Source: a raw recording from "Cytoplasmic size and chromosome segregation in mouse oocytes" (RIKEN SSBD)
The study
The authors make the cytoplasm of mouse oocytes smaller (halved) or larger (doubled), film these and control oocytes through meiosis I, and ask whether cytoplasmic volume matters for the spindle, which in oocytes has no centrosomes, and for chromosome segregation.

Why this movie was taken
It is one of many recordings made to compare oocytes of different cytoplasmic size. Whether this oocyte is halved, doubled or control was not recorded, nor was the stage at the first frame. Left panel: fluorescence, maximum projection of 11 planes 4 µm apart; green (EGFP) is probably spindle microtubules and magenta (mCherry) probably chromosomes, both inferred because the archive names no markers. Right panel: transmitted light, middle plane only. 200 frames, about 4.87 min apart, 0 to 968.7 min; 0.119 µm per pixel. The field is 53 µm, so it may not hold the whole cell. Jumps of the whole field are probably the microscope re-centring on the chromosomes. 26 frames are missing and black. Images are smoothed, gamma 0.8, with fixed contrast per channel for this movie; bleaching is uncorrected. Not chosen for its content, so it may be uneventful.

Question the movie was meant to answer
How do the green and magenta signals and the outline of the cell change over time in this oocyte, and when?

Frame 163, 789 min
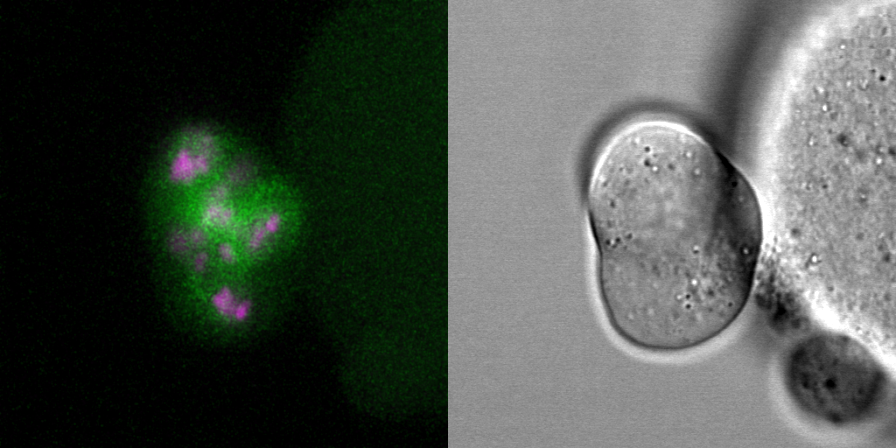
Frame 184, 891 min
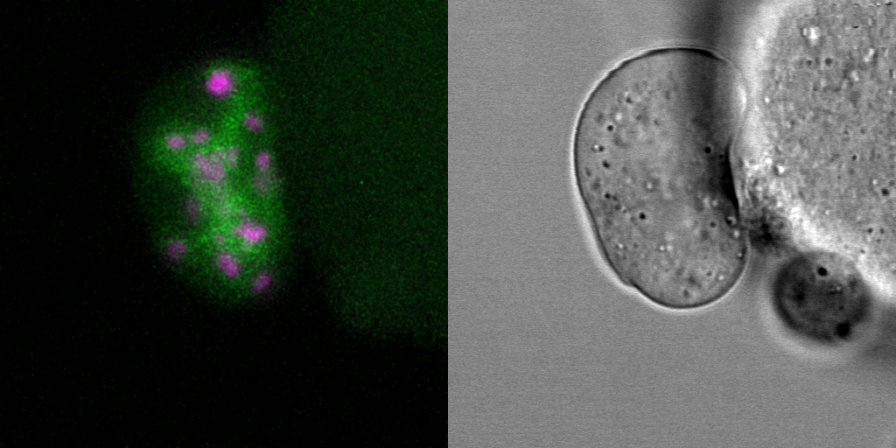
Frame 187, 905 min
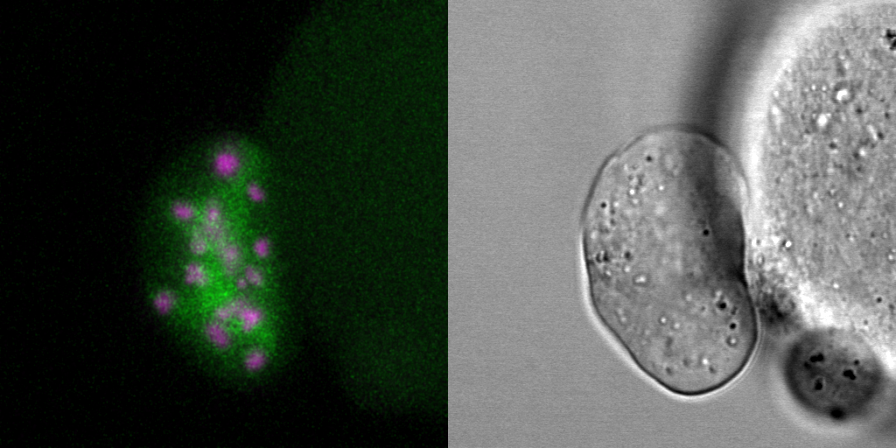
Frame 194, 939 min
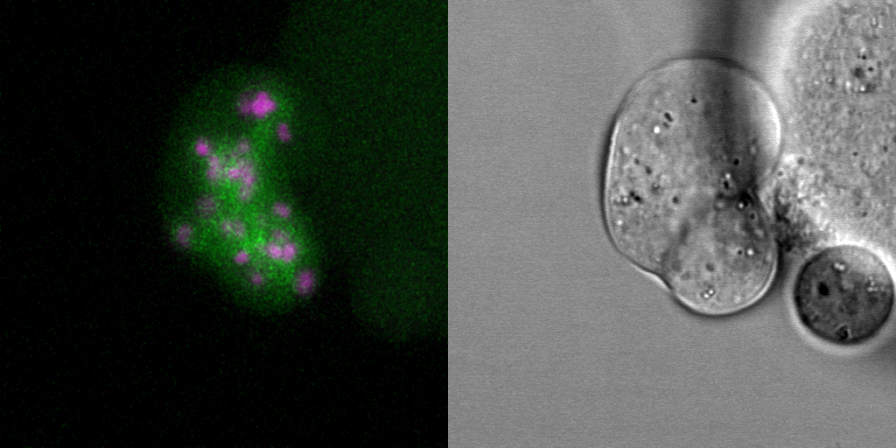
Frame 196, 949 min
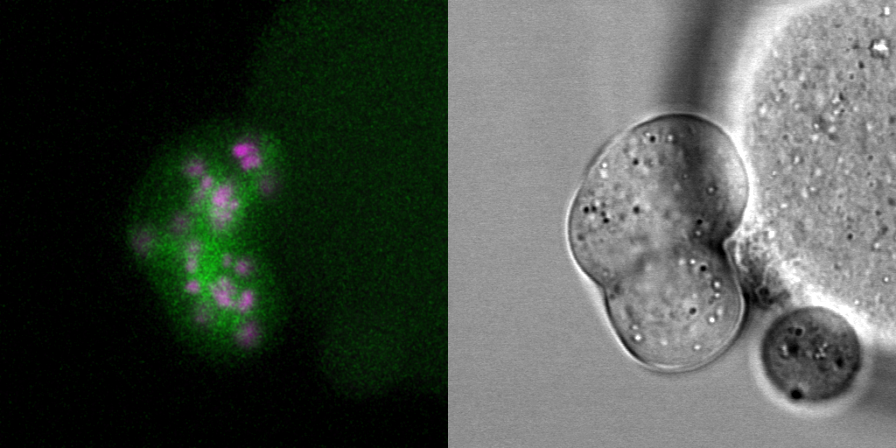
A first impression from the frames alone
Polar body furrows twice and relaxes without an anaphase or central spindle. Seen: a waist with a crossing boundary forms around 793-862 min and opens by 876-891 min. A second one forms around 930-959 min and releases by 964 min. Neither closes below about 14 µm. The chromosomes stay compact and scattered, with no nucleus and no two-set separation. Known: furrowing normally follows a fall in Cdk1 activity and is sustained by a midzone. Inference: the polar-body cortex may run a contractile cycle uncoupled from its chromosome cycle. With only two events, a true rhythm cannot be claimed.

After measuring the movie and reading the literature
Polar body dents and relaxes without dividing
In one mouse polar body filmed for hours after it was pinched off the egg, a shallow notch deepened and flattened again in two uneven bouts while its condensed chromosomes never separated; what caused the notch was not tested.

The tests that would decide the cause cannot be run: no actin, myosin or Cdk1 was imaged, and only projections survive. What follows concerns one polar body and two uneven bouts.

A first polar body normally sits beside the egg and degenerates. This one is followed for about 7.5 hours after extrusion, to the end of recording. It is round at 725-759 min and two-lobed by 769 min. The first reader saw two furrows form and relax without anaphase, and the pixels support part of this.

The free-side concavity of the green silhouette is 0.3-0.4 µm when smooth. It reaches 1.3 µm at 857 min, falls, rises to 0.9 µm at 881 min, lies flat at 905-925 min, and returns at 1.3-1.4 µm at 944-959 min before dropping to 0.6 µm at 969 min. The narrowest chord is about 14-15 µm by eye, against lobes of 17-18 µm. The change is shallow, irregular and mainly one-sided; a notch facing the oocyte persists at 185-200. Before 840 min the silhouette notch barely exceeds its smooth level.

Could projection or focus produce it? Focus can explain the crossing boundary, and rolling can explain part of event 1, since the chromosome pattern drifts. Event 2 is firmer because pose is fairly stable while the silhouette notch comes and goes.

The chromosomes do not separate. A measure that gives 0.98-0.99 and a 15-24 µm gap at anaphase I gives 0.68-0.75 and a gap of at most 3 µm for most of the polar-body record. It rises to 0.79-0.85 at 195-199, but gap and spread do not grow, so this looks like crowding into lobes.

The proposed contractile cycle cannot be decided. Notch depth has no rhythm. The body also rocks in plane near 35 min; this was post hoc, weakens in the second half, does not predict the notch, and is not found in L20, where registration was poor.

L20's polar body also dents and smooths without anaphase, in another pattern. L43's leaves view, and none is seen in L5. So dents recur in 1 of 3 other movies and this waist in none.

My explanation is deformation of a soft cortex by local actomyosin, plausibly chromatin-induced and constrained by attachment (inference). Nearest known is the chromatin-induced actin cap and myosin ring in mouse eggs (PMC3179692); faster autonomous contractions (PMC8982894) and Cdk1-gated waves (PMC5636809) are known too. What is left as new is one late, non-dividing polar body. The search was limited and the source paper was not readable.

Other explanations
1. Cortical contractile cycle uncoupled from the chromosome cycle (the reader's). For: deepening and flattening with compact chromosomes. Against: two uneven bouts in one PB, no rhythm in notch depth (p>0.4), one-sided, no Cdk1 or myosin readout. Likelihood 0.12.
2. Permanently two-lobed body whose orientation or focus changes. For: rolls at 159-162 (axis 55 to 16 degrees); the 164-172 boundary can depend on focal plane; pattern similarity decays over event 1; the attachment-side notch persists. Against: with fairly stable pose at 190-200 the silhouette notch goes 0.35, 1.27, 1.43, 0.60 µm. Likelihood 0.2 as full explanation; probably contributes to event 1. The deciding test, three-dimensional outlines, cannot be run on projections.
3. Early degeneration, osmotic or light stress. For: late times, irregular spindle; polar bodies are described as designed for apoptosis (PMC3179692). Against: no blebbing cascade, GFP retained. Likelihood 0.14.
4. Failed division with cryptic anaphase. For: separability rises to 0.79-0.85 at 195-199. Against: anaphase control 0.98-0.99; gap and spread do not grow. Likelihood 0.04.

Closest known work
Nearest: PMC3179692 (opened at matched passages). Chromosomes or DNA beads in mouse MII eggs induce a cortical actin cap and myosin II ring; cap protrusion and midzone furrowing are separate forces. Same: chromatin-driven cortical deformation. Differs: eggs, not polar bodies; no notch that forms and relaxes. Left as new: only that one polar body does this late, without anaphase.
PMC8982894 (opened at matched passages): periodic cortical contraction waves in mouse embryos, 80-150 s period, also tested in small and enucleated fragments. Same: contractility in small mouse cells. Differs: period about 20-fold shorter than the rocking; 5-min sampling here would alias it.
PMC5636809 (opened at matched passages): Cdk1-gated RhoA/myosin surface contraction waves in starfish oocytes, about 7 min. Same: cortical contraction under cell-cycle control. Differs: coupled to Cdk1 fall.
PMC3913557 (not opened; abstract opening): equatorial actomyosin contraction without division in Ciona notochord. Same: cytokinesis-like constriction without division. Differs: drives elongation.

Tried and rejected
Width-profile waist at threshold 34 followed the microtubule mass, not the membrane, and its minimum often sat at the search limit: rejected. Frames 159-160 of the notch measure included spill-over onto the oocyte: discarded. Periodicity of the notch: not supported. Coupling of rocking to notch: r=0.18, rejected. Periodicity of L20 outline: not supported. Rocking in L20: not found, with poor registration. Could not be run: three-dimensional outlines, actomyosin or Cdk1 readout. A last literature search was refused at the limit, so polar-body literature was not exhausted.

